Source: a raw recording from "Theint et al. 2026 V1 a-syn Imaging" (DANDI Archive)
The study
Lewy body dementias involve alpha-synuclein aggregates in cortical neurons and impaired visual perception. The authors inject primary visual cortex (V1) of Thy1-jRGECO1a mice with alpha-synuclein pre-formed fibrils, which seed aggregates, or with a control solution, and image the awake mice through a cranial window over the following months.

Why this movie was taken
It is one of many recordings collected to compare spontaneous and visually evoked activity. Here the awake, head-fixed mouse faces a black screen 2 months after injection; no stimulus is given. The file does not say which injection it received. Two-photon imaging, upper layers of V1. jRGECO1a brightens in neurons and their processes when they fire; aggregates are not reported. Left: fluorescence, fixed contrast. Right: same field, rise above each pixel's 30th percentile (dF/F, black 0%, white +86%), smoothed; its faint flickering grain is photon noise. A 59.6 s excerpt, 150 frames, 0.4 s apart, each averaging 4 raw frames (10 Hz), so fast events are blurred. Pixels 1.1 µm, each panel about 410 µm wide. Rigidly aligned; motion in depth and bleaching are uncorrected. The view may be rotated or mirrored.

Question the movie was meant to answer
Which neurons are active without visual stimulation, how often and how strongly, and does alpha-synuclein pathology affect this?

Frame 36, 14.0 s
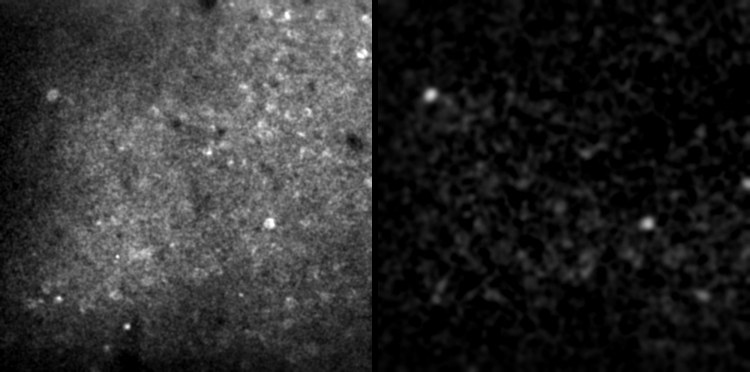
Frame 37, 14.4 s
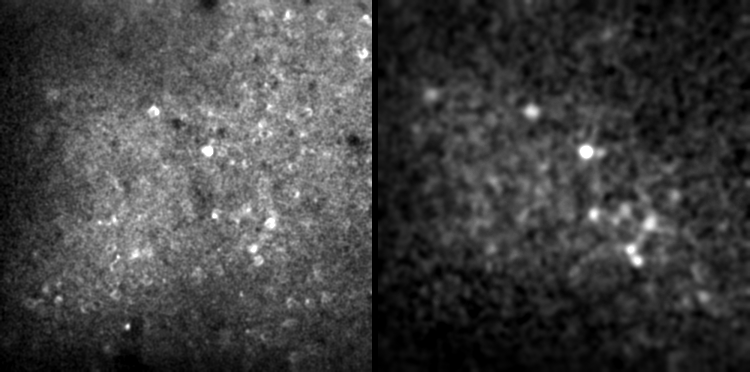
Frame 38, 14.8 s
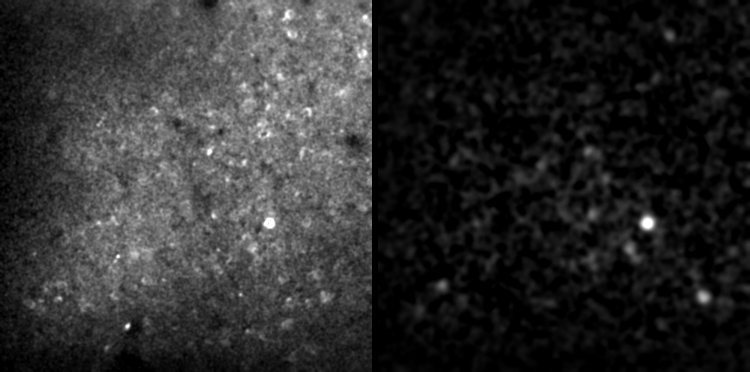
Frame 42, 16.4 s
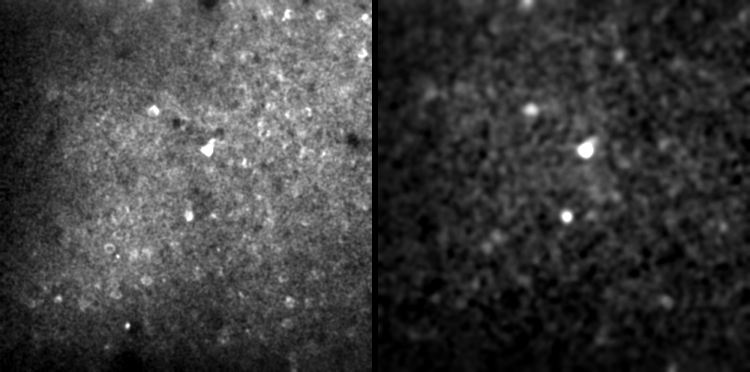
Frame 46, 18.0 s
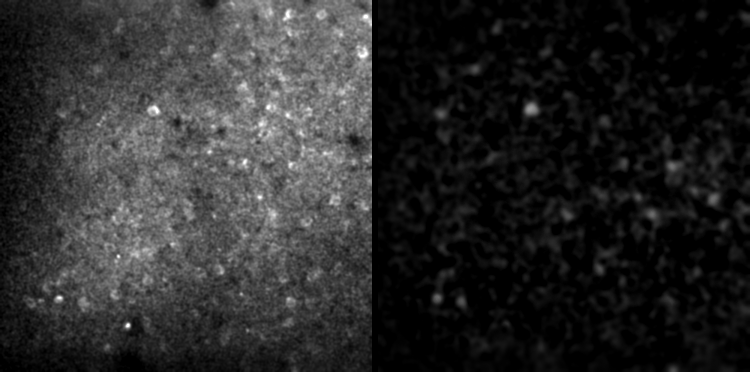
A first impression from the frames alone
A neuron that fires mostly in the gaps around shared events. At one matching position a soma is active at 13.6-14.8 s (between and just after events 2 and 3), at the display ceiling at 20.4 s (before event 5, dimmed by 20.8 s), and at 55.2-56.0 s (between events 9 and 10). It is not prominent at the neuropil peaks at 7.6, 16.4, 21.2, 50.4 or 54.4 s. At 14.4 s it stays active but looks weaker than at 14.8 s. Weakly coupled 'soloist' neurons are known in cortex. Active avoidance of the peaks, for example through inhibition, would be more unusual and is only a guess. Its neighbour 35 µm away tends to fire at the peaks instead.

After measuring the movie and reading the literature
A neuron's 'gap firing' is probably chance timing
One mouse visual-cortex neuron fires three bursts that peak just beside moments of shared activity, but over this minute it does not fire less than chance at those moments, although a month earlier the same cell was among the least coupled in its field.

The decisive test, an event-triggered average over the full 300 s recording, could not be run: only a clipped 60 s excerpt is available. What can be tested goes against the claim for this movie.

The neuron is real: a ring-shaped soma 33 µm from the named neighbour, keeping its shape when it brightens. It fires three bursts, at 13.2-14.8, 19.2-20.8 and 55.2-56.0 s, and is close to baseline at six strong shared peaks. So far the first reader saw correctly.

'Fires mostly in the gaps' does not hold. The first burst starts on the 13.2 s peak and runs through the 14.4 s one; its apparent weakening at 14.4 s is absent before neuropil subtraction. The second rises as the tissue brightens towards 21.2 s. Only the third lies clearly in a quiet interval. Two of 14 active frames fall on the 11 peaks, against 0.94 expected, and 6 lie within one frame, against 2.8. Correlation with neuropil is +0.36, with 89 of 121 active cells lower; with other somata it is +0.13 to +0.40, depending on subtraction. None of 2,000 synthetic gap-only cells was as positively coupled to neuropil.

Results against my reading: the dip tests have little power (2-12% for three bursts). Coupling weakens in the second half, to +0.02 at full subtraction. And in the recording made a month earlier the same soma (field shifted 30 px) is among the least coupled: 7 of 168 cells lower against neuropil. Against other somata, at full subtraction, it is negative (-0.27, beyond all 131 shifts). That negative value fades to -0.15 (p 0.053) with 0.7x subtraction and to +0.03 with none, and there is no significant deficit at event peaks. It supports loose coupling in that minute, not event avoidance. An earlier statement that negative cells are rarer than chance is withdrawn: the count is 10, 61 or 99 of 679, depending on method.

Data handling matters. Clipping flattens the bursts, 0.4 s averaging hides order within events, and a 60 s excerpt with three bursts can produce gap timing by chance. Single-plane imaging leaves neuropil contamination that raises coupling; subtracting it can lower coupling too far.

Cause, cell type and synuclein involvement are untested; the claim covers one cell. The source paper could not be opened. The nearest opened paper, PMC6557841, already describes a continuous range from soloists to choristers in awake mouse V1; nothing beyond it is established here. Commitment: chance timing about 70%, soloist about 26%, avoidance about 4%.

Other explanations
Weakly coupled 'soloist' (about 26%). For: in rec_16235949 the same soma (30 px field shift, local match r=0.79) has r=-0.02 to -0.03 with neuropil (7 of 168 ROIs lower) and is 2nd to 7th lowest of 168 in soma coupling in five of six variants, 17th in the sixth. Against: here its coupling is mid-range or above. One minute each cannot separate real change from sampling.
Active avoidance or inhibition (about 4%). For: with 1.0x subtraction the 1-month cell is negatively correlated with other somata (r=-0.27, 0 of 131 shifts lower; -0.17, p 0.04 after removing slow trends); lag-0 event average 0.05 against 0.14-0.15 at 1.2-2 s earlier. Against: this depends on subtraction (0x r=+0.03; 0.7x r=-0.15, p 0.053, and -0.04, p 0.35 after trend removal), and there is no deficit at population peaks (p 0.18-0.68) or neuropil peaks (p 0.33). The main movie shows none. Mechanism untested.
Neuropil subtraction: accounts for the apparent weakening at 14.4 s, not the bursts.
Motion or focus: unlikely; soma shape kept, correlation with a sharpness index 0.14.
Events cutting bursts short: one-frame decay ratios 0.31, 0.52, 0.74 lie within the population 10-90% range 0.23-0.82.

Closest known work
Nearest: PMC6557841 (opened at passages). Two-photon spontaneous activity in layer 2/3 of awake mouse V1: pyramidal cells span a continuous range from soloists to choristers, and 42% of SST interneurons are active but uncorrelated with SST neighbours. Same: area, preparation, spread of coupling. Differs: GCaMP, not this disease model, pairwise within-type correlation, and no cell said (in the passages read) to fire in gaps. What is left as new: nothing established.
PMC13171287 (opened at passages): macaque V1/V4; cells can act as soloists on average and choristers in other conditions. Differs: species, spikes, task.
PMC8643497 (opened at passages): synuclein fibril seeding, awake two-photon in S1, increased whisking-associated correlation. Differs: group-level pairwise measure, other area.
PMC6450901 (abstract only): high and low population coupling coexist in rat motor cortex.
Okun et al. 2015 is cited in PMC13171287; the id I tried was unavailable, so it was not read.

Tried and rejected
Withdrawn: my earlier statement that negatively coupled cells are rarer than chance. Over five movies, below the 5% shift threshold: 10 of 679 ROIs with 0.7x subtraction, but 61 of 679 (9%) with 1.0x and 99 of 679 (15%) against other somata. The count depends on the subtraction and settles nothing; 1.0x may over-subtract, 0.7x may leave shared neuropil.
ROI radii 4, 5, 7 px: correlation stays positive. Decay-corrected trace: +0.25 to +0.42, no significant deficit at peaks.
rec_16235952 (3 months): no convincing registration, score 8 against 33 for 1 month. rec_16236278 was not opened.
Not runnable: event averages on the full 300 s or at 10 Hz, running or pupil covariates, cell type, injection group.

